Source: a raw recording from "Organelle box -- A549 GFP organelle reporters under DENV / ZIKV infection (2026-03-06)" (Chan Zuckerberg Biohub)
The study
Live A549 human lung adenocarcinoma cells, each well carrying one GFP organelle marker, were imaged in 3D every 6 h on a spinning-disk confocal in two uninfected wells, one dengue-infected well and one Zika-infected well. The collection allows organelle and cell appearance to be compared across these conditions. For this marker there are 17 uninfected, 9 dengue and 9 Zika fields.

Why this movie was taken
It is one uninfected control field, well B3, not chosen for what it shows. Left, grey: GFP-tagged VPS35, a marker for retromer/endosomes, as a maximum projection that may not span the cells' whole depth. Right, grey: label-free phase reconstructed from brightfield, one plane. Four frames, at 0, 6, 12 and 18 h after the first; filming began a few hours after virus was added to the infected wells. Scale 0.353 µm per pixel. Fluorescence is reduced in size, with gamma 0.7 and fixed contrast; the brightest parts can saturate. Bleaching, drift and focus are uncorrected. Cells can move, divide or detach unseen between frames. No nuclear, membrane or infection channel is shown. Fields of one well may overlap and are not independent replicates.

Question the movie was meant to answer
Without virus, how do the VPS35 signal and the cells' shape, number and arrangement compare across the 18 h, and what, if anything, changes?

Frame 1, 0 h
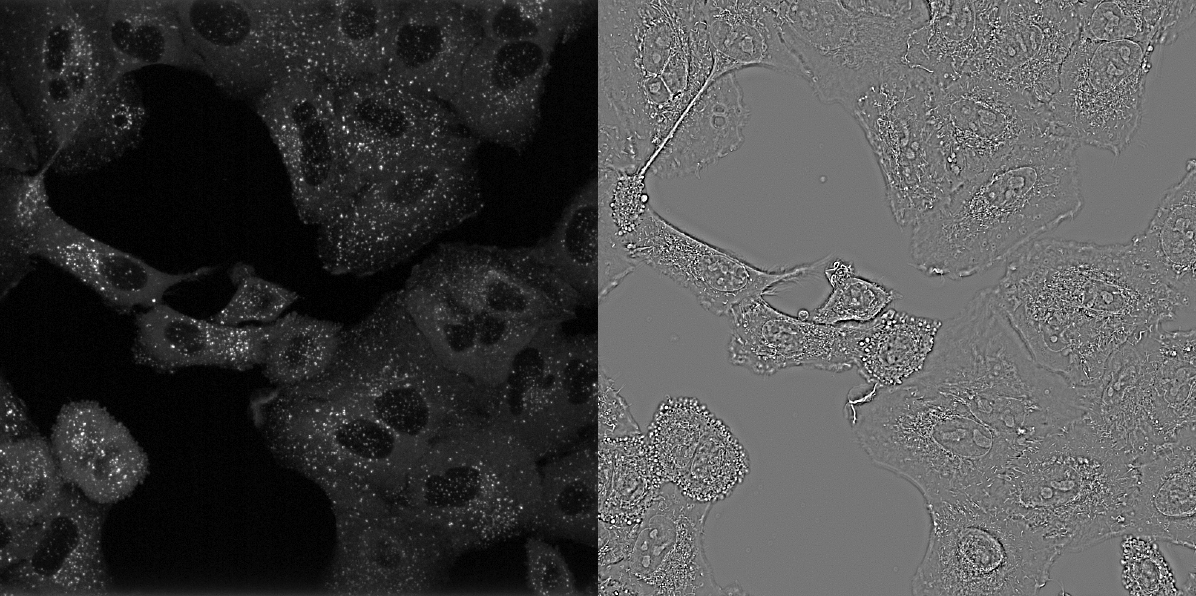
These A549 lung carcinoma cells keep VPS35, the core of the retromer coat, in two exchanging pools: one diffuse in the cytosol, the other bound to endosomes. In other work, retromer is recruited by Rab7 and SNX3 to endosomal membrane (PMC6031384), where it rescues cargo from lysosomal degradation and returns it to the Golgi or, with SNX27, to the plasma membrane (PMC4231307). This uninfected well shows how far that system and the monolayer change by themselves, the baseline against which dengue and Zika effects must be judged.

At the start both pools are visible: discrete VPS35 puncta stand out from a cytosolic haze that nuclei largely exclude. The few puncta over nuclei probably lie above or below them, since this is a projection. Broad, flat cells scatter their endosomes widely, whereas the elongated cell bordering the gap and its neighbour concentrate them on one side of the nucleus, probably near the microtubule-organising centre, toward which dynein carries endosomes. A thin lamella nearby carries a VPS35-free round body about 5 µm across, ringed by endosomes. It is much smaller than the main nuclei, so it may be a vacuole or a micronucleus.

The culture is subconfluent, with cohesive sheets around open substrate covering about a third of the field. A long, taut process joins a small granular mass, at the tip of the elongated cell, to the upper-left sheet, suggesting migration or retraction, though which cell owns it is unclear. One thick, compact body is poorly spread or rounding. A cell on the right and one at the upper left each have several nuclear profiles, so they may be multinucleate.

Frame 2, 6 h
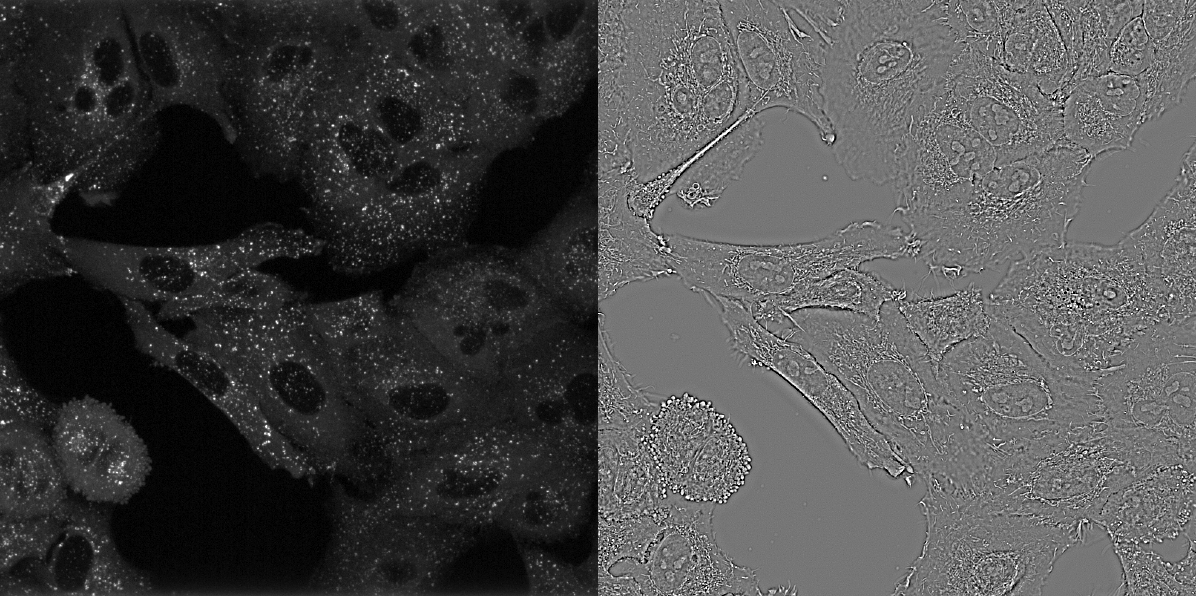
The cells bordering the gap have spread and rearranged, turning a loose chain into a more continuous bridge, and open substrate falls from about a third of the field to about a quarter. The elongated cell, if correctly matched across the 6 h, now reaches the upper sheet. The small blebbed cell probably lies flattened against it. Below, another cell has stretched along the free edge beside a broad, flat cell that probably advanced from the lower sheet, and the rounded neighbour is probably the thick, angular cell now wedged between the bridge and that sheet. These matches keep the number of cells here unchanged, but 6 h gaps leave them uncertain. Actin-driven protrusion and new adhesions probably drive this.

VPS35 endosomes have repositioned too: in the elongated cell most clustered on one side of the nucleus, but now most lie on the opposite side and extend into the protrusion. Motor transport along a reoriented microtubule array could explain this. Elsewhere VPS35 remains both punctate and diffuse, with no field-wide shift in haze or in punctum density.

The thick, compact body remains unspread, with two dim, nucleus-like patches either side of a central groove and an endosome cluster beyond each. A brief mitotic rounding is therefore unlikely; a binucleate cell or two cells pressed together fits better. The taut process stays behind with its granular mass, shorter and thicker, apart from the bridge, so it probably belongs to an adjoining cell.

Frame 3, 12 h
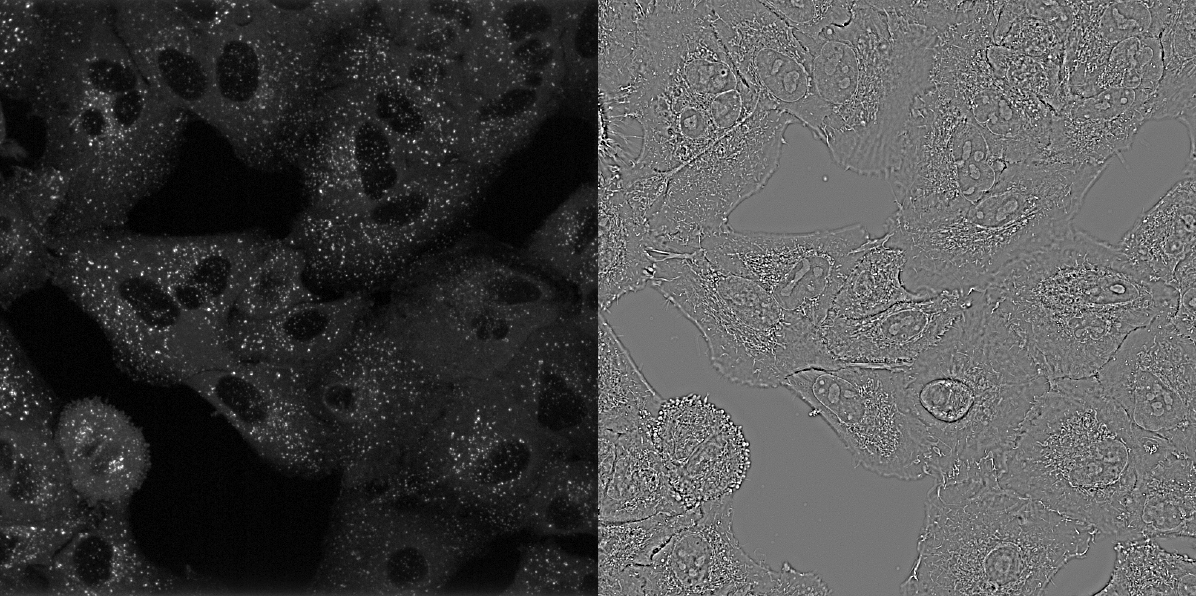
The bridge cells have kept spreading, turning narrow, stretched shapes into a broad, flat sheet. It seals the slit against the upper-right sheet, and the loose spaces between its cells have largely filled. To the upper left, a wide, flat margin has grown out past the taut process. A thin line still runs along much the same course between cells, so the process was probably flattened or thinned into a cell border as neighbours spread around it, although retraction by its owner is possible. The remaining gap is smaller, with a smoother edge, and open substrate is down to about a fifth of the field. Spreading and rearrangement can explain this closure; no division is visible.

VPS35 endosomes follow the new shapes. In the former elongated cell's position, puncta now surround the nuclei instead of lining a protrusion, although neighbours' rearrangement makes matching uncertain. One large oval and one two-lobed nuclear profile lie there, from one or several cells. VPS35 remains both punctate and cytosolic.

The compact body has barely changed and still shows two dim patches flanking a central ridge, so its unspread state is long-lived. In a broad cell across the gap from it, a sharply rimmed round body about 18 µm long lies beside the endosomes. It is the only nucleus-like profile in that cell, so it is most likely the cell's own nucleus, rounded up and partly overlain by cytoplasm; a vacuole or an engulfed cell is less likely.

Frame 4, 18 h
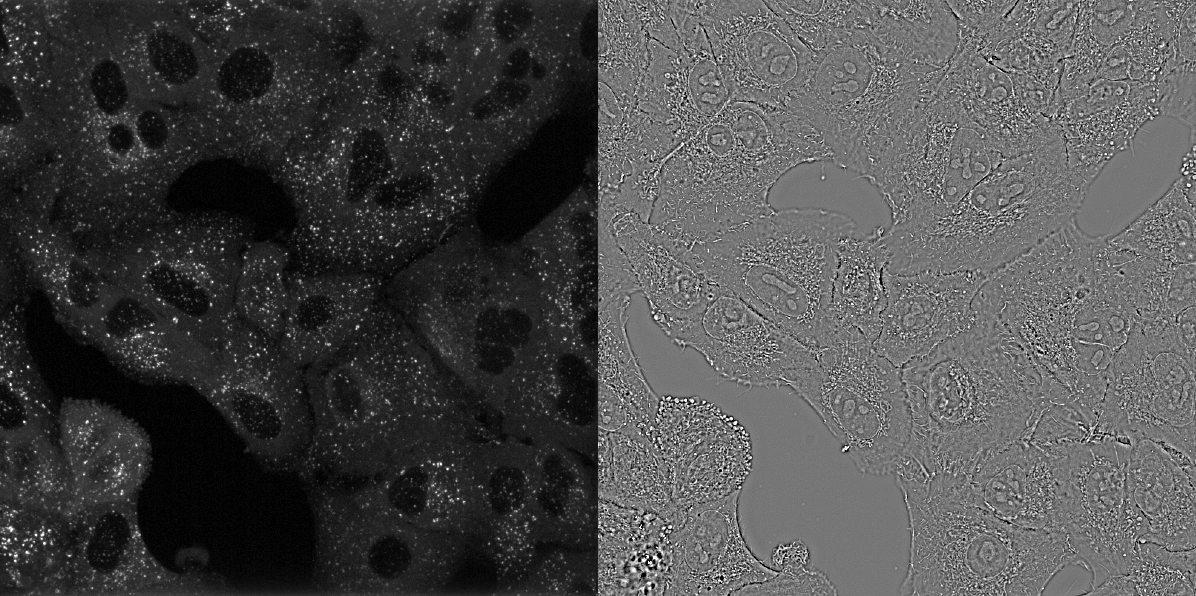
The free-edged cells have closed in further, shrinking the upper gap to a smooth crescent of about half its earlier area and narrowing the left channel, while the gap at the right barely shrinks. Along the bridge's lower margin, two smaller nuclei now sit side by side where one large oval nucleus lay, each with its VPS35 endosomes clustered on the side facing away from the other. Their areas, about 125 and 165 µm² against 250 µm² before, are about what halving a nucleus's volume would give. With the mirror arrangement this suggests recent division, with endosomes regathered around each daughter's microtubule-organising centre, though a neighbour moving in could also explain it. The two-lobed nucleus became the elongated one beside them, with matching area and nucleoli.

In the multinucleate cell on the right, the cluster of small profiles is replaced by a broad, lobed mass of nuclei, so its nuclei flattened, regrouped or re-formed, or a neighbour's moved in.

The compact body keeps its area and its bright haze, still about twice the field's typical level, but its beaded rim has gone where it meets neighbours, so it has formed closer contacts rather than spread. A rough, rounded mass and a small blebbed body at the lower left may be dying cells or fragments.

Across 18 h VPS35 remains punctate and cytosolic, without clear field-wide redistribution; uninfected cells' endosome layout varies mainly with shape and contacts.

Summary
VPS35 is the core of retromer. In other work this coat is recruited to endosomes, where it rescues cargo from lysosomes and returns it to the Golgi or plasma membrane (PMC4231307). In these A549 cells it stayed in two pools for 18 h, as endosomal puncta and as a cytosolic haze largely excluded from nuclei.

The cells changed more than the marker did. At 0 h a loose chain of elongated cells crossed open substrate between cohesive sheets. By 6 h these cells had spread into a bridge, and by 12 h they formed a broad sheet joined to its neighbours, with the taut process reduced to a thin line between cells. By 18 h the upper gap was a small crescent. Endosomes followed these shapes: some were clustered beside nuclei at 0 h, extended into a protrusion at 6 h, and surrounded nuclei at 12 h. Microtubule motors probably moved them. At 18 h two adjacent nuclei with mirrored endosome clusters suggested a division that took place between frames.

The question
Partly answered. Cells became flatter, more joined and more confluent in every interval: open substrate fell from about 33% of the field to 24, 19 and 14%, with the largest change between 0 and 6 h. Two other uninfected fields, one from this well and one from the other, also closed (41 to 25% and 33 to 13%), so closure is usual in controls, though its timing differs. VPS35 remained punctate and cytosolic. Its median haze varied by about 4%, detected puncta stayed at 48 to 53 per 1000 µm² of cell area, and their spacing changed little; the two other control fields were similarly stable. Bleaching and focus are uncorrected, so small changes cannot be excluded. Cell number is unresolved. One division is likely at 18 h, but an extra nucleus at the lower right could be an arrival, cells may have crossed the field's edge, and possible dying material appears at the lower left. One field with 6 h gaps cannot give rates or represent all the controls. Viral effects should be compared at matched density and cell shape.

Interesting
1. The compact body stayed thick for all 18 h, with a VPS35 haze about twice the field's typical level, and only gained closer contacts with its neighbours by 18 h. From 6 h two dim patches flanked a central ridge, with endosomes clustered beyond them. It could be a binucleate cell or two daughters pressed together, poorly attached or stressed; mitotic arrest fits poorly. Confidence is high for the persistence, moderate for two nuclei and low for the cause. DNA and membrane labels in 3D would separate these.

2. Clustered nuclear profiles occur at the right and at the upper left from 0 to 18 h. The upper-left trio persists, whereas the right-hand group changes from small profiles at 12 h to a broad, lobed mass at 18 h. They could reflect failed cytokinesis, nuclear lobing or overlapping cells. Confidence is moderate that at least one cell has an abnormal nucleus. DNA, lamin and membrane labels in 3D would test it.

3. A sharply rimmed round body lies in a broad cell at 12 h, and an oval, nucleus-like body partly covered by granules occupies its place at 18 h. No other nucleus is seen in that cell, and another cell with a similar rim at 0 h later shows an ordinary flat nucleus. A temporarily rounded nucleus is therefore most likely, with moderate confidence; a vacuole or an engulfed cell is not excluded. DNA, membrane and LAMP1 labels would distinguish them, and frequent imaging would show whether it is the same body.

